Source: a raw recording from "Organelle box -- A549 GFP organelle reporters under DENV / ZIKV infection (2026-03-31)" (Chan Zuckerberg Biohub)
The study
Live A549 human lung adenocarcinoma cells, each well carrying one GFP-tagged organelle marker, were imaged in 3D every 6 h on a spinning-disk confocal, either uninfected or infected with dengue or Zika virus. The collection allows organelles and cell shape to be compared across these conditions.

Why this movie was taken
It is one of nine fields from the dengue well C3 with this marker, not chosen for what it shows; fields may overlap and are not independent replicates. Left: GFP-tagged EEA1, a marker for early endosomes, as a maximum projection that may not span the cells' whole depth (gamma 0.7, fixed contrast, brightest parts can saturate). Right: label-free phase of the same field, one plane. Scale 0.352 µm per pixel. Only 4 frames, at 0, 6, 12 and 18 h after the first; filming began a few hours after virus was added, exact delay and dose not given. No channel reports which cells are infected. Cells can move, divide or detach unseen between frames. Bleaching, drift and focus are uncorrected. Uninfected (wells A3, B3) and Zika (D3) movies share the format.

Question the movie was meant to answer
In a well given dengue virus, do the EEA1-GFP signal and the cells' number, shape or arrangement change over 18 h, and if so how?

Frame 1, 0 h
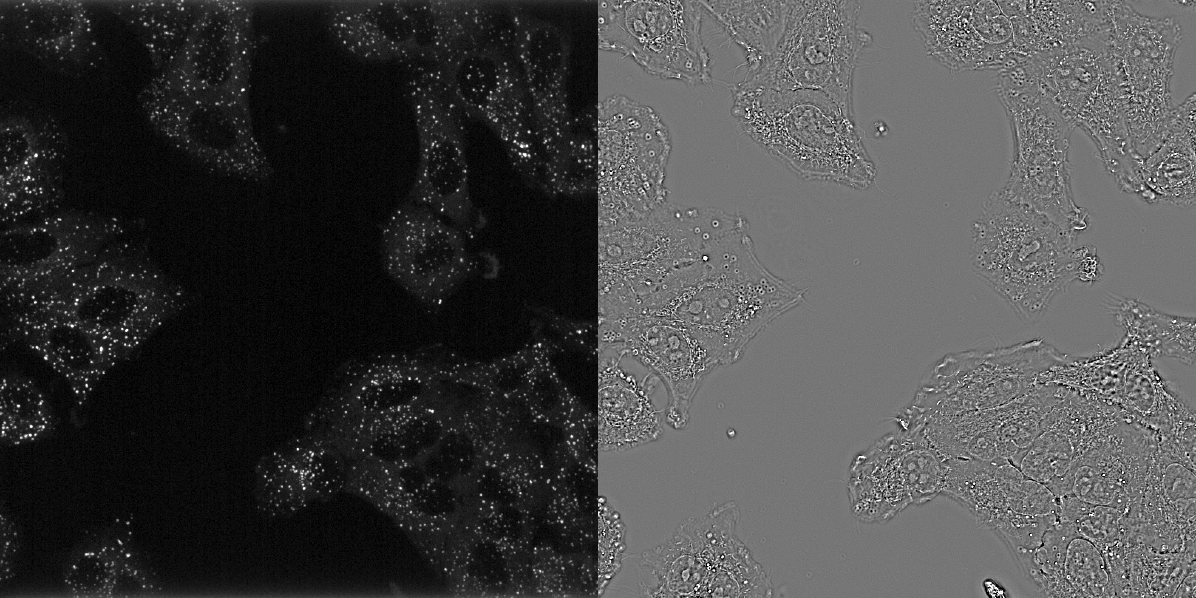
These A549 lung epithelial cells carry GFP-tagged EEA1, a tether that early endosomes recruit from the cytosol through Rab5 and the lipid PI3P. EEA1 helps incoming vesicles dock and fuse with early endosomes, which then sort cargo for recycling or degradation. In other work, dengue virus usually enters by clathrin-mediated endocytosis, passes through this compartment, fuses from acidified endosomes and then replicates on ER membranes. Because filming began hours after virus was added, much of the first entry wave may already be over; the movie mainly asks whether the endosomes and cells change as infection could progress.

At this point the endosomal system looks dispersed and intact. Each cell holds many separate EEA1 puncta throughout its cytoplasm, over a faint haze that is probably unbound EEA1. Nuclei exclude the haze, and puncta overlying them likely sit above or below in the projection. Some cells gather brighter puncta into local clusters, and haze and puncta vary between neighbours, which could reflect expression level or cell thickness as easily as infection.

The cells are mostly flat and adherent, with clear nuclei and nucleoli, and form islands separated by open substrate. A granular, bleb-like body beside one cell may be debris. Nothing here identifies infected cells.

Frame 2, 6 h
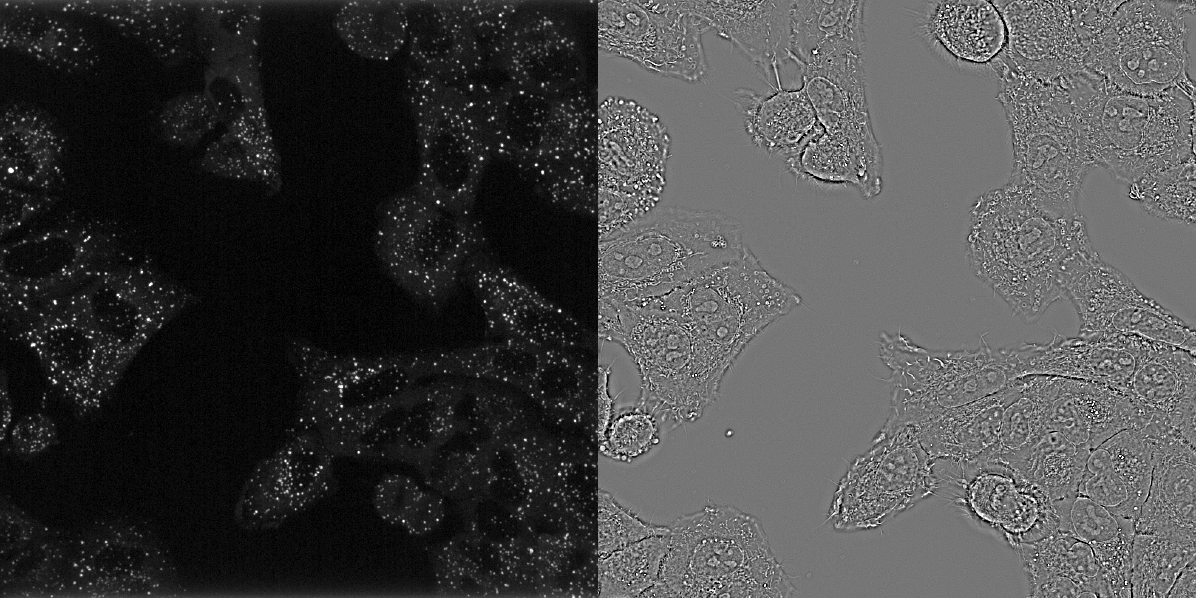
Cells are dividing, and the endosomal system keeps its dispersed, punctate organisation while they do. EEA1 still marks many separate puncta in most cells over a similar faint haze, so its recruitment to endosomes persists, with no field-wide loss, swelling or collapse toward nuclei. The endosomes themselves probably turned over many times in 6 h, so individual puncta cannot be matched.

In the lower island, a two-lobed body with fine retraction fibres is best read as a cell caught in late division. Each lobe holds one narrow zone that excludes the EEA1 haze; the two lie about 10 µm apart on either side of the waist, as separated chromosome sets would. Its puncta lie around these zones, so both future daughters would inherit early endosomes.

In the upper-left group, two small neighbouring cells sit where one broad, flat cell lay, which suggests a recent division. At the top edge a large cell has rounded, probably for mitosis, though stress or early detachment could also round single cells. The rounded cells retain EEA1 puncta.

Elsewhere, a puncta-rich cell now bridges the central cell and the lower island, whose upper-left edge has spread outward, consistent with migration and new contacts. None of this points specifically to dengue.

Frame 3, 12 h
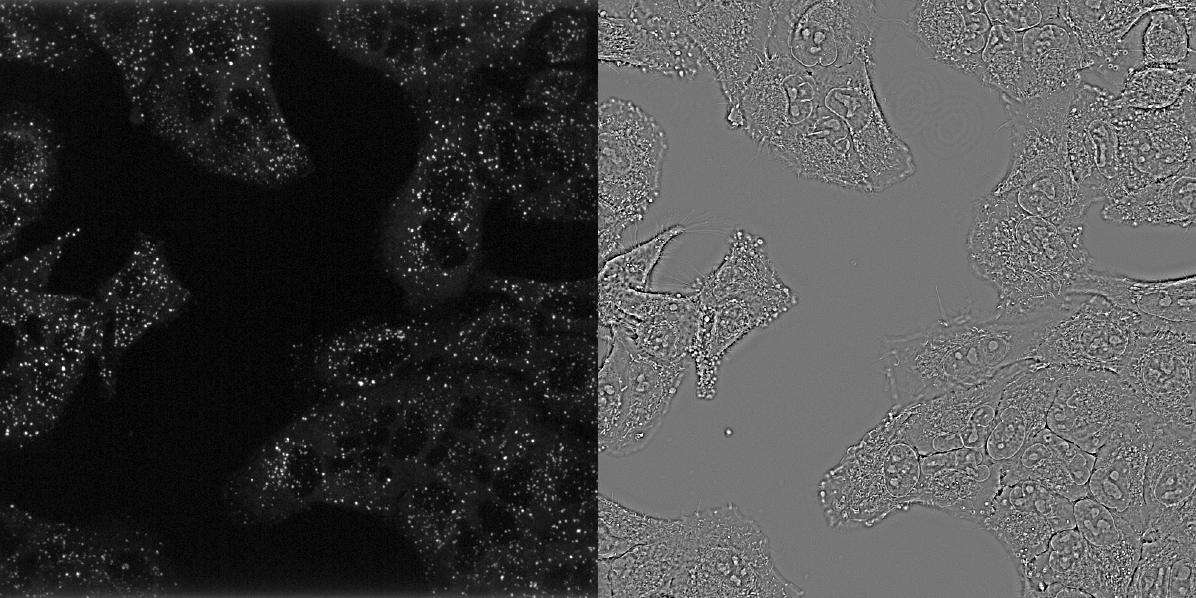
The rounded cells have mostly re-spread, which fits cells that rounded to divide rather than to die. In the upper-left group, the two compact neighbours have flattened into a broad sheet with several distinct nuclei. In the lower island, flat, nucleated cells now occupy the site of the two-lobed body, probably its daughters, and closely packed nuclei lie where the top-edge cell had rounded. In other cells, daughters re-spread along retraction fibres into their mother's footprint (PMC7614879). New compact cells near the upper-right edge could be dividing or stressed.

The left-hand group is instead losing cohesion. One cell has drawn into an angular body beside a narrow tail that may belong to it or to a neighbour, and another cell has thinned into a pointed process, opening gaps where cells adjoined. Fine retraction fibres span the largest gap, so these cells pulled back from ground they had recently covered. Actomyosin-driven retraction probably explains this, during migration or after a division: the angular body appears to hold two nuclei where one lay before. A virus-induced shape change cannot be excluded. EEA1 puncta remain numerous there and line up in single file toward the tip of the thin process, probably confined by its width or carried along its microtubules.

Across the field EEA1 stays punctate and dispersed, with local clusters beside some nuclei as before, so early-endosome identity persists without a recognisable infection-linked shift.

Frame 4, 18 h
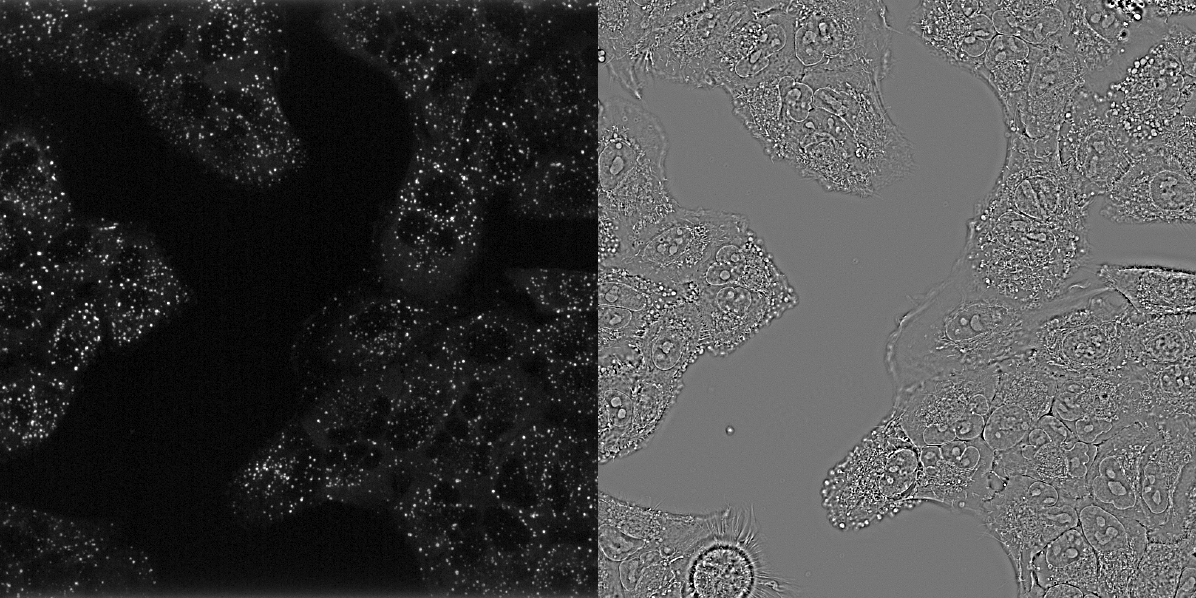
The left-hand group has regained cohesion: the gaps have closed, the narrow tail and pointed process are gone, and flat, nucleated cells meet along a continuous front. Its loss of cohesion at 12 h was therefore transient, which favours ordinary migration or division over lasting virus-induced retraction. EEA1 puncta remain abundant there, and in one cell they ring the nucleus, probably because its cytoplasm is narrow.

At the lower left, a cell has rounded into a sphere with radiating retraction fibres, a typical mitotic shape, although detaching cells can leave such fibres too (PMC10165398). Its few, faint puncta may reflect low expression or limited projection depth. The cell at the lower island's upper-left edge has pushed out a broad, thin lamella that reaches the central cell, while the former bridging cell has drawn back into a narrow body behind it. At the upper right, one cell is strikingly packed with granules and dark, clumped material sits at the edge, perhaps stress or death; no matching set of enlarged EEA1-positive vacuoles appears in that cell.

Over 18 h, then, cells rearranged and divided without widespread loss: they covered about 69% of the field, against 57% at first, while EEA1 stayed punctate and dispersed. Without an infection marker, this cannot exclude subtle dengue effects.

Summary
EEA1 is recruited to early endosomes by Rab5 and PI3P and helps incoming vesicles fuse there before cargo is sorted. Dengue usually enters cells through this pathway. These A549 cells kept a dispersed, punctate EEA1 population throughout while they divided and rearranged.

At 0 h, most cells were flat, in islands separated by open substrate. By 6 h, several had become compact or rounded; one two-lobed cell held a separate haze-free zone in each lobe, as expected in late division, and kept its puncta. By 12 h, flat, nucleated cells occupied those sites, while the left-hand group retracted and opened gaps spanned by retraction fibres. By 18 h, those gaps had closed, another cell had rounded with long retraction fibres, the lower island's upper-left edge cell had spread a broad lamella, and an upper-right cell was packed with granules beside dark, clumped material.

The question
The movie answers this partly. EEA1 remains punctate and dispersed: puncta density stays at 6.1 to 6.7 per 100 µm² of cell area, and the brightness and size of puncta barely change. The measurement would show a loss of about a quarter of the puncta or a clear enlargement, but not subtler or single-cell changes. Three uninfected fields look similar (6.7 to 8.0 per 100 µm²).

Cell number and arrangement do change. Cells cover 57% of the field at 0 h and 69% at 18 h, and visible nuclei rise from about 30 to more than 40, though lobed nuclei and edge crossings make the count rough. Division and migration both contribute. Cells round and re-spread, and the left-hand group opens and closes; rounding and angular, retracted cells also occur in uninfected fields. Covered area grew by about 15 to 31% of its starting value in three dengue fields and by 37 to 40% in three uninfected ones. That could mean slower expansion, but fields from one dengue and two uninfected wells, starting at different densities, cannot establish it. Nothing here attributes a change to dengue; that needs an infection marker and more wells.

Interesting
1. The cell at the lower island's tip has a dense EEA1 cluster beside its nucleus in all four frames. If it is one cell, it may maintain a juxtanuclear endosome pool, perhaps through dynein. The cluster is clear; identity and mechanism are uncertain. Frequent imaging with a centrosome marker and nocodazole or dynein inhibition would test this.

2. Several closely packed nuclei, some lobed, occupy the upper-left group at 12 and 18 h, after two compact cells at 6 h, without clear borders between all of them. Failed cytokinesis or fusion could produce multinucleate cells, but faint borders may be missed; confidence is low. Uninfected fields also contain lobed and tightly packed nuclei, so this may be ordinary for A549. Membrane and DNA labels with faster imaging would decide.

3. The upper-right cell is packed with granules at 18 h, and granules also line the lower-island tip cell. An uninfected field contains a similarly packed cell from 6 to 12 h, with far fewer such granules there by 18 h, so infection is not required. The granules are not seen as enlarged EEA1 vacuoles; blebs, lipid droplets, late vacuoles or stress are possible. LysoTracker, lipid and viability dyes, then dengue NS3 or dsRNA staining of the same cells, would test this against uninfected wells.

